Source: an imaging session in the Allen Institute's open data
# Layer 6 feedback cells take turns as gratings come and go

Halfway through this session the gratings stopped and the screen turned grey, and most of the corticothalamic neurons in this patch of mouse visual cortex fell almost silent. For half an hour they had been reporting the orientation of moving stripes, rarely missing a trial. In their place a minority, one cell in eight, carried most of the activity for six minutes, rising and falling with the animal's movement. When the gratings returned, the two sets changed places again.

The thalamus therefore seems to hear from different cortical cells depending on whether there is anything to see. This session, one hour in one mouse, shows what each set carries. It also caught a 4–6 Hz ringing that appeared mainly when the mouse stood still, and three minutes in which the visual response all but vanished.

## The circuit and the experiment

Signals from the eye reach primary visual cortex through the lateral geniculate nucleus of the thalamus. Corticothalamic cells in cortical layer 6 send axons back. Other work has shown that they excite thalamic relay cells directly and inhibit them by way of the reticular nucleus, and that they turn down the cortical layers above them through a specialised interneuron (summarised in Spacek et al., 2022, eLife). They have a reputation for saying little. Under anaesthesia they are sharply tuned but fire about 0.1 spikes per second (Vélez-Fort et al., 2014, Neuron).

Here the Ntsr1-Cre line, which marks these cells, drove the calcium indicator jGCaMP8s in an awake, five-month-old female. Two-photon imaging at 14 frames per second followed 608 cell bodies at nominal depths of 408, 454 and 494 µm. That is shallow for layer 6, so the cells' identity rests on the genetic label. Three further planes near the surface held fine labelled processes, with too little signal to study singly. Activity is given as ΔF/F, the fractional rise in fluorescence. The neuropil, the mesh of labelled dendrites and axons around the cell bodies, was measured separately and subtracted.

The mouse had no task. She walked slowly on a disc about 45% of the time and watched some 1,100 drifting gratings, each lasting two seconds with one second of grey between. They moved in eight directions and varied in contrast (5–80%) or drift rate (1–15 cycles per second, Hz). Six minutes of grey divided the session in two. The logged stimulus times ran one second late and have been shifted to match. Findings 1 to 7 leave out the last seven minutes, which are the subject of finding 8.

## What the cells carry

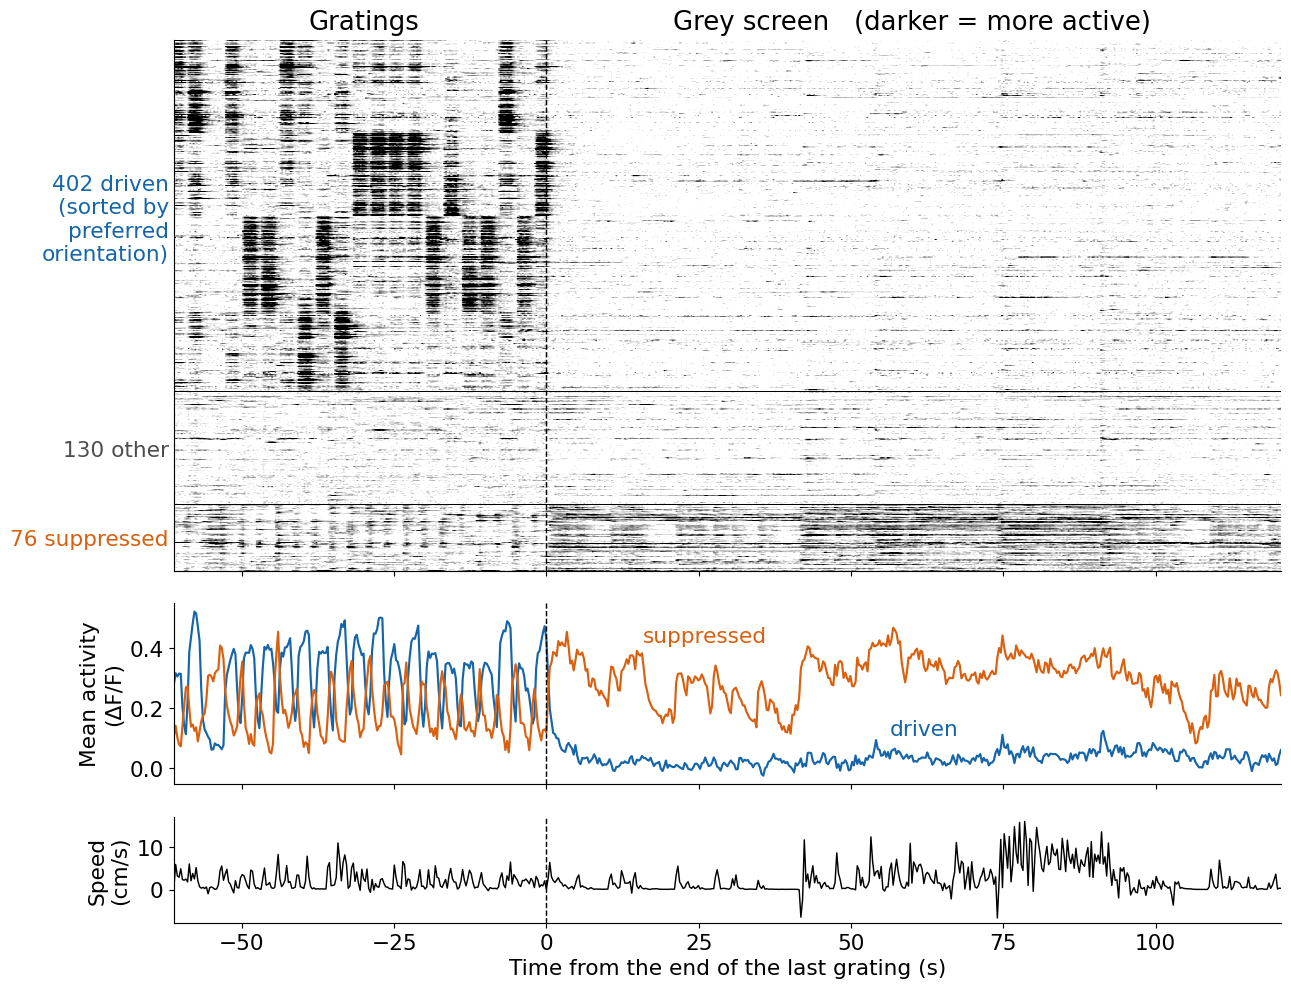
**1. Gratings and grey engage largely different cells.** Strong gratings clearly drove 402 cells (66%), raising fluorescence by more than 0.2 ΔF/F at the best stimulus. They suppressed 76 cells (12.5%). The remaining 130 responded weakly or inconsistently. The figure shows the handover at the start of the grey period.

The median driven cell was active, meaning at least 0.3 ΔF/F above rest, for 24% of the time during a run of strong gratings and for 0.3% of the time on grey. The suppressed cells changed less, because they recovered in the gaps between gratings. The median one was active for 17% of that run (7% late in each grating) and for 26% of the grey period. This small group supplied 64% of all the active time on grey, although the grey period played no part in defining it. The exchange was unequal: on average 20% of all cells were active at any moment during gratings, and 7% on grey. Suppressed cells made up 21% of the top plane and 9–11% of the deeper two.

What little the driven cells did on grey bore almost no trace of their tuning. Pairs preferring the same direction were correlated at 0.035, and pairs with orthogonal preferences at 0.034. Even the 125 most active driven cells showed at most a slight bias. During gratings, by contrast, like-tuned pairs shared their trial-to-trial fluctuations (0.07, against 0.01 for orthogonal pairs). This suggests that the orientation groups are assembled by shared visual input and do not ignite by themselves, although cells resting far below threshold could hide connections.

Activated and suppressed corticothalamic cells with complementary activity have been reported before (Augustinaite and Kuhn, 2020, Current Biology). Here the two looked like the ends of a continuum, with no gap in the distribution of responses. Neuropil subtraction can also exaggerate suppression. Even so, 28 of the 76 cells dimmed significantly with no subtraction at all, while the tissue around them brightened.

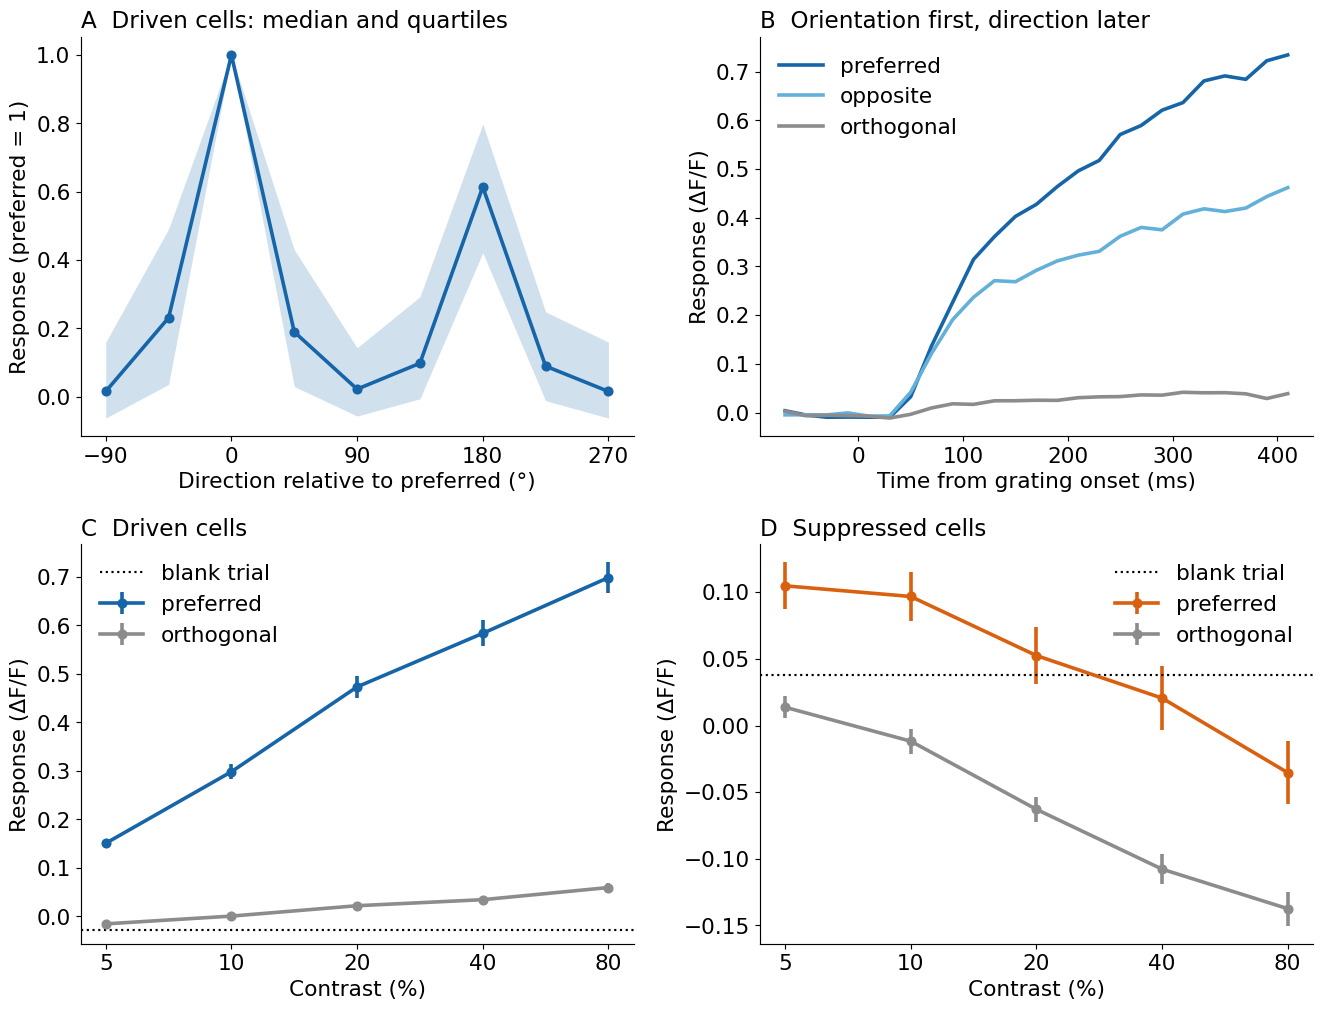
**2. Driven cells give a sharp, dependable report of orientation.** The median driven cell responded to its best grating with about 0.85 ΔF/F, judged on trials not used to choose that grating. It responded on each of the five or so such trials, and the size varied by only 23%. Turning the stripes by 45° cut the response to about a fifth, and turning them by 90° cut it to 2% (panel A). Direction mattered much less. Reversed motion still gave 61%, and only 16% of driven cells favoured one direction by more than three to one. Tuning remained clear without neuropil subtraction, though less extreme (an orientation selectivity index of 0.64 instead of 0.94, where 1 is perfect).

All eight directions were about equally represented. Neighbours within 25 µm differed in preferred orientation by 46°, as random pairs would.

The cells were also sensitive. Their preferred response grew by a roughly similar step with each doubling of contrast, from 0.15 ΔF/F at 5% to 0.70 at 80% (panel C). A single trial of population activity identified which of eight directions had been shown 77% of the time at 5% contrast, and 97% at 10%. Fast motion did not defeat them. Half (49%) preferred 8 or 15 Hz, and the average response at 15 Hz was slightly larger than at 1 Hz.

These cells are thus sparse mainly because they are selective: given the right stimulus, they respond strongly. Intracellular recordings show that their synaptic input is already tuned (Vélez-Fort et al., 2014), and the spike threshold would sharpen it further. Wakefulness may explain the vigour seen here, but so may selection, because dim, silent cells are easily missed by imaging.

**3. Orientation is there from the first response, and direction follows.** Averaged over many trials, the driven cells began to respond about 50 ms after a strong grating appeared (panel B). Between 40 and 100 ms, the orthogonal grating already evoked only 6% of the preferred response. The opposite direction, however, evoked 90%. That figure fell to 70% in the next 100 ms and settled at 61% after 300 ms.

The probable reason is simple. Stripes have an orientation the instant they appear, but must move some distance before they have a direction. Broadly in keeping with this, the early response to the opposite direction was 96% of the preferred one at 1 Hz, but 77% at 8 Hz and 84% at 15 Hz. Such early, tuned responses leave little time for a loop through higher areas. They point to drive from the thalamus or a short local path, though this session cannot tell which.

Cells then built up in a repeatable order. Most reached half their peak between 0.13 and 0.42 s, and they largely kept their ranks across separate sets of trials (correlation 0.80). Depth did not set the order. Faint gratings slowed the whole population, from a half-rise of 0.15 s at 80% contrast to 0.48 s at 5%. These rise times include the indicator's own sluggishness.

**4. Many suppressed cells are tuned too, and faint gratings can excite them.** Strong gratings suppressed these cells on average, but faint gratings of the right direction excited them (panel D). About half were measurably tuned at 5–10% contrast. With the direction chosen in one half of the session and tested in the other, a 5% grating raised the group's activity by 0.10 ΔF/F. A blank trial gave 0.04, as the cells recovered from the preceding grating, and the orthogonal grating gave 0.01. At 80% contrast, that same preferred direction gave −0.04 and the orthogonal one −0.14. Sixty of the 76 cells responded more to the faintest version of their preferred grating than to the strongest.

The two curves slide down almost in parallel. Subtracting too much neuropil would mimic this, and with no subtraction the group's preferred response was nearly flat across contrast. In the most clearly suppressed third of the cells, however, it fell by about four fifths even then.

Such a slide is what tuned excitation would produce if it were riding on untuned inhibition that grows with contrast. One guess is that the driven cells supply this inhibition through local interneurons, so that one set actively silences the other. Suppressed input from the thalamus could do the same. In either case, raising contrast changes which cells carry the feedback as well as how much of it there is.

**5. The previous grating mainly weakens responses to faint ones.** Calcium signals were sustained: 92% of driven cells still held more than three quarters of their peak in the final half second. Calcium took about 0.6 s to decay, however, so the firing beneath this plateau probably fell to half its opening rate or less. In the runs where every grating was strong, repeating a direction after the one-second gap left the late response unchanged. It was 100% of normal after the same direction (44 trials) and 100% after an orthogonal one (100 trials).

Adaptation did show where contrast varied. A weak grating (5–20%) gave 13% less signal when it followed a strong grating of the same orientation than when it followed one of another orientation. For a strong grating the loss was 7%. Calcium left over from the first grating hides part of the loss. Allowing for it, weak responses shrank by a fifth to a third, and strong ones by a tenth to a sixth. Fatigue in orientation-specific inputs, or in the cells themselves, would explain this, since it would matter most near threshold.

## How the animal's state changes the circuit

**6. Walking matters more, in proportion, to the suppressed cells.** With slow drift over the session allowed for, walking enlarged the driven cells' responses to strong gratings by 12%, or about 0.08 ΔF/F. It did not enlarge their responses to faint gratings, which were 7% smaller, a difference within chance. The suppressed cells' activity between gratings rose by a similar amount from a much lower level, from 0.15 to 0.25 ΔF/F, or about 70%.

On grey, walking added 0.13 ΔF/F to the suppressed group and 0.02 to the driven group. The suppressed group's mean followed speed with a correlation of 0.64. Half of its cells individually rose with speed, but 14% fell, so the group was not uniform. The mouse never paused for more than about six seconds on grey, so the handover of finding 1 is that of a restless animal.

A shared arousal signal could produce this pattern, by moving cells that are already firing while leaving those far below threshold silent. Acetylcholine is one candidate, since it acts directly on layer 6 pyramidal cells in auditory cortex (Vattino et al., 2026, Cerebral Cortex). No pupil measurement was available, so movement and arousal cannot be separated here.

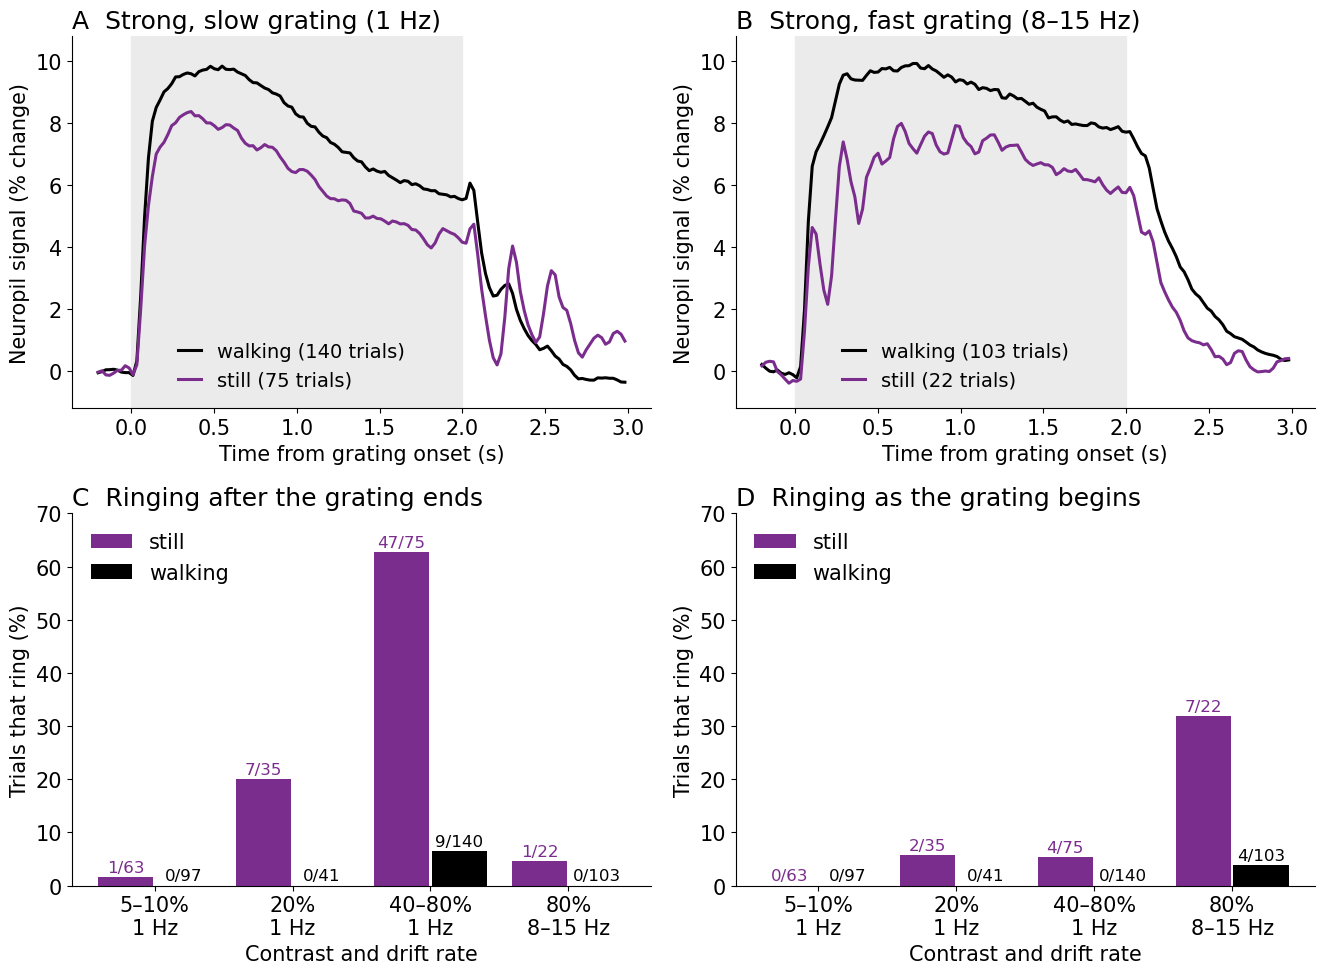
**7. In the still mouse, layer 6 rings as slow gratings end, and sometimes as fast ones begin.** The neuropil pools the activity of many labelled cells. While the mouse walked, its signal fell away after a strong, slow grating with one small bump. When she stood still, it plunged and rebounded repeatedly, peaking about 0.06, 0.32 and 0.55 s after the grating ended (panel A). That is a rhythm of about 4 Hz. The first rebound was nearly half as large as the visual response itself.

Ringing, defined as an oscillation larger than on about 95% of comparable walking trials, followed 47 of 75 strong 1 Hz gratings in the still mouse, against 9 of 140 during walking (panel C). It recurred in separate rests early, midway and late in the session. Even in the still mouse it almost never followed gratings of 5–10% contrast (1 of 63), or strong gratings drifting at 8–15 Hz (1 of 22).

Fast gratings could instead set off ringing as they appeared, usually at 5–6 Hz (panels B and D). This happened on 7 of 22 still trials, nearly all from one late rest, against 4 of 103 walking trials. Gratings drifting at 4 and 8 Hz evoked the same rhythm, so the circuit was not simply following the stripes.

Brain movement is an unlikely cause, because the signal rose and fell together across the whole field and barely appeared in the surface planes. Cell bodies oscillated little more than their surroundings, however, so the rhythm cannot be assigned to particular cells.

Visually evoked 3–5 Hz oscillations are known in mouse visual cortex, where they reduce responsiveness (Einstein et al., 2017, Journal of Neuroscience), and have been tied to the visual thalamus (Nestvogel and McCormick, 2022, Neuron). This session suggests that the feedback arm of that loop takes part in such a rhythm. A plausible mechanism is that an abrupt drop in drive lets relay cells hyperpolarise and fire rebound bursts, which arousal would prevent by keeping them depolarised. That account does not explain why fast gratings triggered ringing at their start rather than their end.

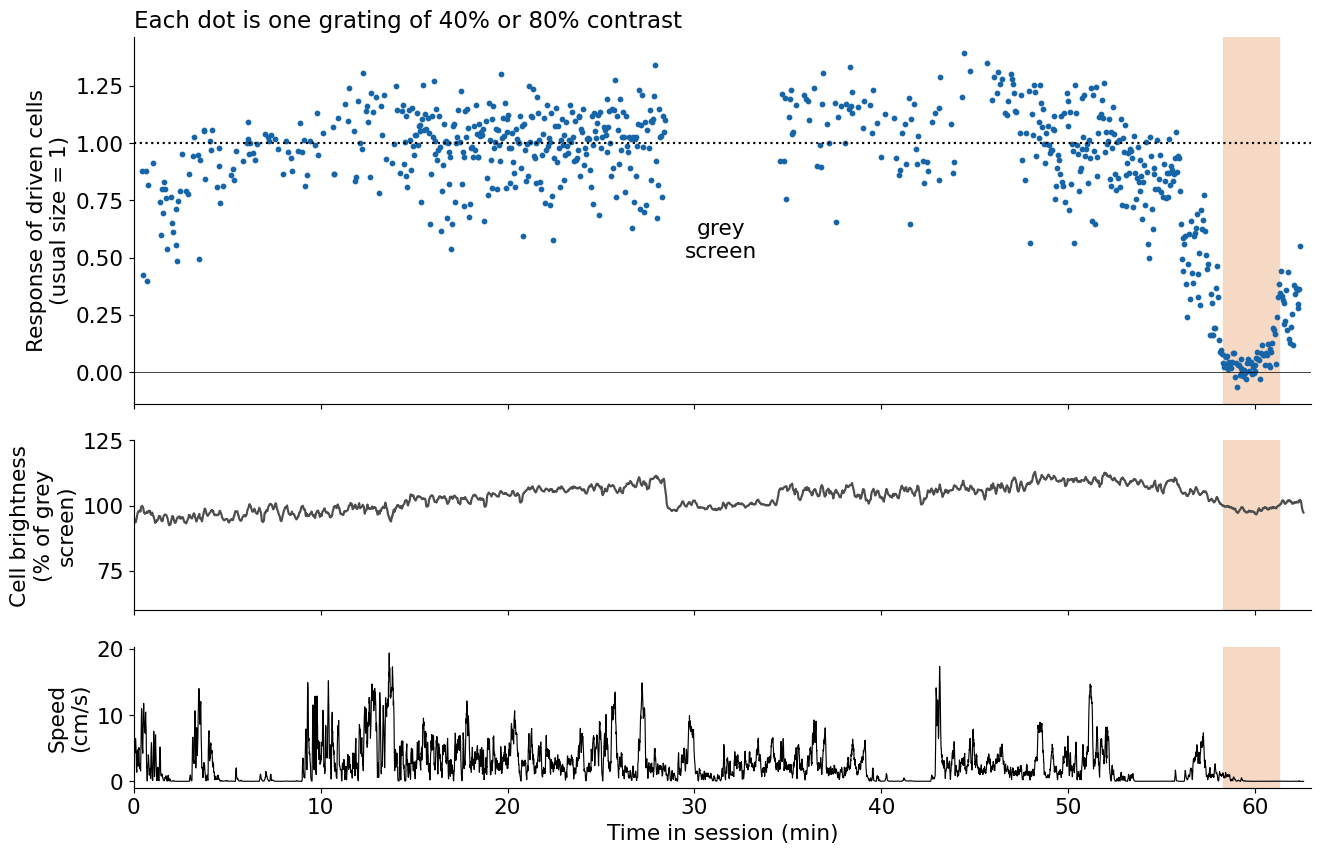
**8. Late in the hour, the visual response nearly disappeared.** At minute 56 the driven cells began to fade. For three minutes (shaded in the figure), their response to full-strength gratings was 4% of its usual size. It had recovered to only 31% when the session ended. The suppressed cells stopped being suppressed at the same time.

The microscope had not lost the cells. They kept 99% of their grey-screen brightness, the pattern of bright and dim cells was preserved, and focus ended within 3 µm of where it began. The cells that had been active on grey were still the most active ones. Gratings were still being shown, because the tiny remaining response identified their direction on about half of trials, against 12.5% by chance.

Stillness alone does not account for it. Three earlier long rests left responses at 85–96% of normal, and responses had already fallen to 60% during a final bout of walking. The best guess is that less of the image was reaching the retina, through a closing eyelid or a film over the eye. One observation hints at drowsiness as well: the suppressed cells, though freed from the gratings, were only about half as active as during the brief pauses on grey. Without a view of the eye, the cause stays open. The episode should not be read as evidence that layer 6 gates vision.

## What this suggests about feedback

In this mouse, corticothalamic activity ranged between two poles. A large set of cells, quiet on a blank screen, delivered a fast and sustained statement of orientation and contrast, changed only modestly by walking or, for strong gratings, by the last stimulus. A small set was active on a blank screen, especially when the animal moved, responded to faint patterns and gave way to strong ones.

It is tempting to think that the small set keeps the thalamus ready when the scene is empty, and that the large set shapes transmission once there is a pattern to transmit. That remains a guess. The thalamus was not recorded, and nothing here shows whether the two sets are distinct cell types or contact different targets. If they do, experiments that switch all Ntsr1 cells on or off together are mixing two signals that the cortex normally sends in turn.

